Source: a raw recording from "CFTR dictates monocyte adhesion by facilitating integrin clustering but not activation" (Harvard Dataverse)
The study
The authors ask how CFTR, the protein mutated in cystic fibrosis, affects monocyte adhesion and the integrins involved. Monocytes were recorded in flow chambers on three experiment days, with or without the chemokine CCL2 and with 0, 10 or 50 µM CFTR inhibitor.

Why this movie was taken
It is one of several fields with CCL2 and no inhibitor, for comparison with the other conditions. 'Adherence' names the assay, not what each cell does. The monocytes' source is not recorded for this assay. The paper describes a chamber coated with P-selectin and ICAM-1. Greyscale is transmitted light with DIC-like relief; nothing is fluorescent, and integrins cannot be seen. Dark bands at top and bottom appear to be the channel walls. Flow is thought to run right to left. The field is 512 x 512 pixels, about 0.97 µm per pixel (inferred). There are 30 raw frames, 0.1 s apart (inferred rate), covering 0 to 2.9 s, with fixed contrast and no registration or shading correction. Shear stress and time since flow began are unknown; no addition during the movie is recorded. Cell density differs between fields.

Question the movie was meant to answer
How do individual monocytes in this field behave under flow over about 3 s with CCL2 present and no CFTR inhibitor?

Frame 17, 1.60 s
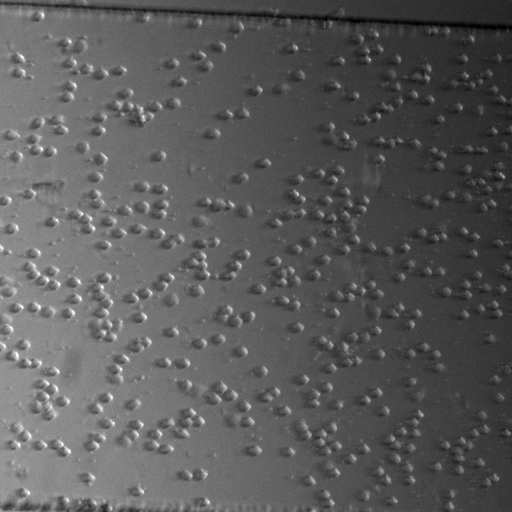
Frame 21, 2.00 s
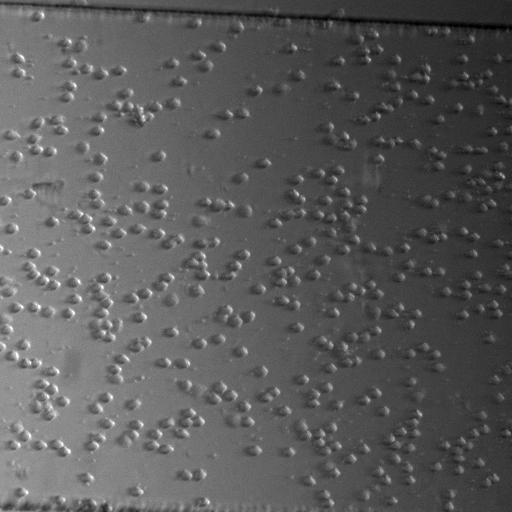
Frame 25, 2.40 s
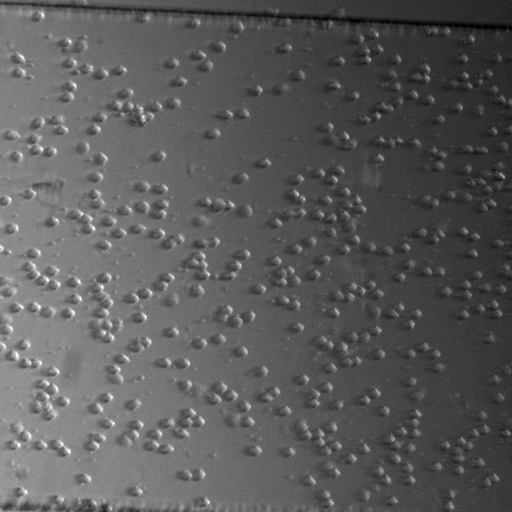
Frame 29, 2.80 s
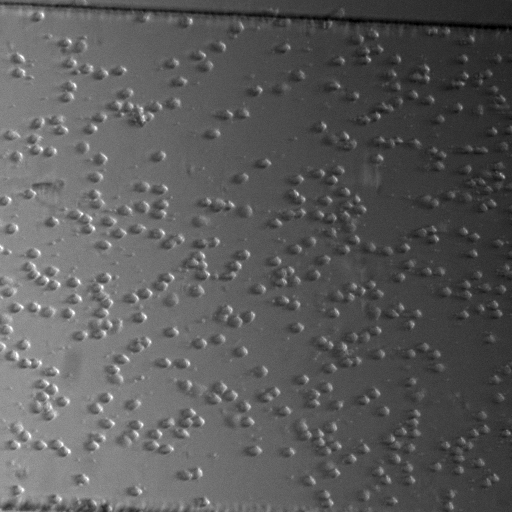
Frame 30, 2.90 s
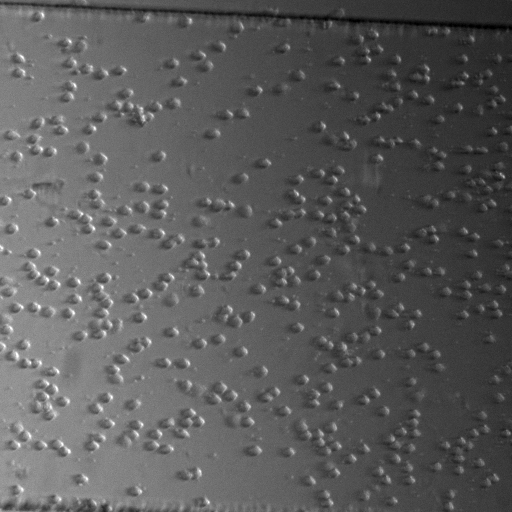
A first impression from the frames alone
A clump-edge monocyte lets go and is held again about 26 µm downstream within 0.1–0.2 s. Seen: the cell holds at the clump edge to 2.5 s. At 2.6 s a faint track and a blurred body lie downstream. At 2.7 s a sharp round cell rests about 26 µm away and keeps its place. Other cells released in this field left at 1 mm/s or more, so full release does not always mean loss. Known: P-selectin–PSGL-1 bonds form fast enough to catch a slow cell near the surface. Inference: the cell either never lost every bond (for example it paid out a membrane tether) or was slowed in the wake of the clump and recaptured. The background does not say which, and a tethered run with a fixed stop length would be a distinct mechanism.

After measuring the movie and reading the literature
Creeping monocyte slips past its neighbour, stops behind it
One white blood cell that had been creeping along a stuck neighbour slipped round it within about 0.1–0.2 s and stopped just downstream of it; a similar passage was seen once in another recording, and what holds the cell cannot be told.

No test available here can show what holds this cell, and the counts do not give neighbours a special role. What is seen is narrower. One monocyte at a clump edge jumps 26 px, about 25 µm, downstream between 2.5 and 2.7 s and is at rest for the last three frames. A similar passage occurs once in the five other movies opened, but that cell rolled on.

The focal jump is secure. The field does not drift. Frame 27 contains an empty origin, a half-contrast image of the cell near its final place, and a curved streak round the neighbour's flank, stronger than any of 206,363 overlapping boxes on unchanging ground. Nothing arrives from upstream, so a chance landing is very unlikely. The frames are raw, without projection or averaging. My reference images are medians of a few frames, but the jump is plain in single raw frames. The 0.1 s sampling does hide the moment of release, and the short file hides whether the stop lasted.

The cell was not simply holding before the jump. It crept 10 px along its neighbour over about 2 s, passed round it and stopped 18 px downstream of its centre. In CCL2 field 3 a cell rests against a lone adherent cell, arcs over its flank, stays beside it for about 0.4 s and moves on. These are 2 of 28 slowly moving cells with another cell close ahead in six movies.

Several measurements cut against a neighbour effect. Candidate hops begin near another cell in 6 of 15 cases, fewer than the roughly 10 expected from crowding. About 17% of the free ground in this field already lies just downstream of some cell. The centre distance varied from 18 to 9 px, so a fixed-radius swing is not shown. Hop lengths vary, so a fixed stop length is not supported, and the hop detector makes false links.

The likeliest account is jerky rolling past an obstacle with bonds kept or quickly remade. Brief release and recapture behind the neighbour remains open, and a long tether is possible but not needed. With so few events nothing can be said about CCL2 or the inhibitor.

The nearest paper opened, PMC3281875, already describes capture of tumour cells on the downstream side of an adherent neutrophil; neutrophil secondary capture is reviewed in PMC8113856. Only the monocyte example and its path are left as new. The source paper could not be opened; the dataset record does not mention the event.

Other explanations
(a) Full release for part of a frame, then recapture in the slowed flow behind the neighbour: about 30%. For: the transit occupies only part of a frame and ends in the lee. Against: nothing decisive; the streak fits this equally well.
(b) Long membrane tether back to the old site (the first reader's example): about 10%. 25 µm is possible, as PMC4928115 reports 2-30 µm, but no tether is visible, and usual tether-break jumps are about 2 µm.
(c) A different cell landed as the first left: about 2%. The streak starts at the origin and nothing arrives from upstream in frame 27.
(d) Drift, repeated frames or another artefact: <1%.
A fixed stop length, the first reader's distinct mechanism, is not supported: 15 candidate hops in six movies span 5.0-24.1 px by the tracker.

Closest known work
Nearest: PMC3281875 (opened, passages). It states that moving tumour cells tend to be captured by an adherent neutrophil on its downstream side, and calculates lower drag during contact. Same: a cell held just downstream of an adherent cell. Differs: tumour cell with neutrophil; here a monocyte already on the surface passes from the upstream to the downstream side of another.
PMC8113856 (opened, passages): secondary capture between neutrophils by L-selectin and PSGL-1; cells arrive from flow.
PMC4928115 (opened, passages): neutrophils rolling on P-selectin, tethers 2-30 µm, jumps on tether breaking, one very large jump when several broke within about 0.5 s; no obstructing neighbour.
PMC8230032 (opened, passages): tethers up to about 20 µm, jumps of about 2 µm.
Left as new: only the monocyte example and its path round a neighbour. Search covered titles and abstracts of open papers only; older classic papers on neutrophil-neutrophil interaction and on hydrodynamic recruitment were not opened.

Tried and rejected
Results against the reading:
- Hops are not enriched near neighbours. 6 of 15 candidate hops start within 20 px of another cell (my first version said 5; the correct count from a check is 6). The share of all cells with such a neighbour is 24-78% by movie; weighting by where the hops occurred gives about 10 of 15 expected. The detector works less well in clumps, so this does not show avoidance either.
- Landing behind a cell is not rare ground: 2.4-16.8% of free ground by movie, 16.8% in this one.
- 26 of 28 movers with a cell ahead made no such passage; some of these are at the channel wall or were tracked only briefly.
- The centre distance to the neighbour fell to 8.9 px before the jump, so the cells overlap in projection or the template centres are biased.
- The upstream-direction control gave 5 false links against 15 downstream candidates, so the small hops are partly detection error.
- A step-change test for complete releases and arrivals found too few to compare with chance; in the main movie it found no clean release, and the only clean arrival was the focal landing.
- My first streak statistic used a box that overlapped the origin cell: it read -1.05 and -2.58 in frames 25 and 26, which I had left out, and -4.63 in frame 27 was close to the 0.1 percentile (-4.67) of a null that included moving cells. The clear box and static null in a check replace it.
- Contact after landing: the profile between the two cells shows at most 1-2 px at background level, which fits touching or a narrow gap.
The first reader's '1 mm/s or more' for other released cells was not measured.

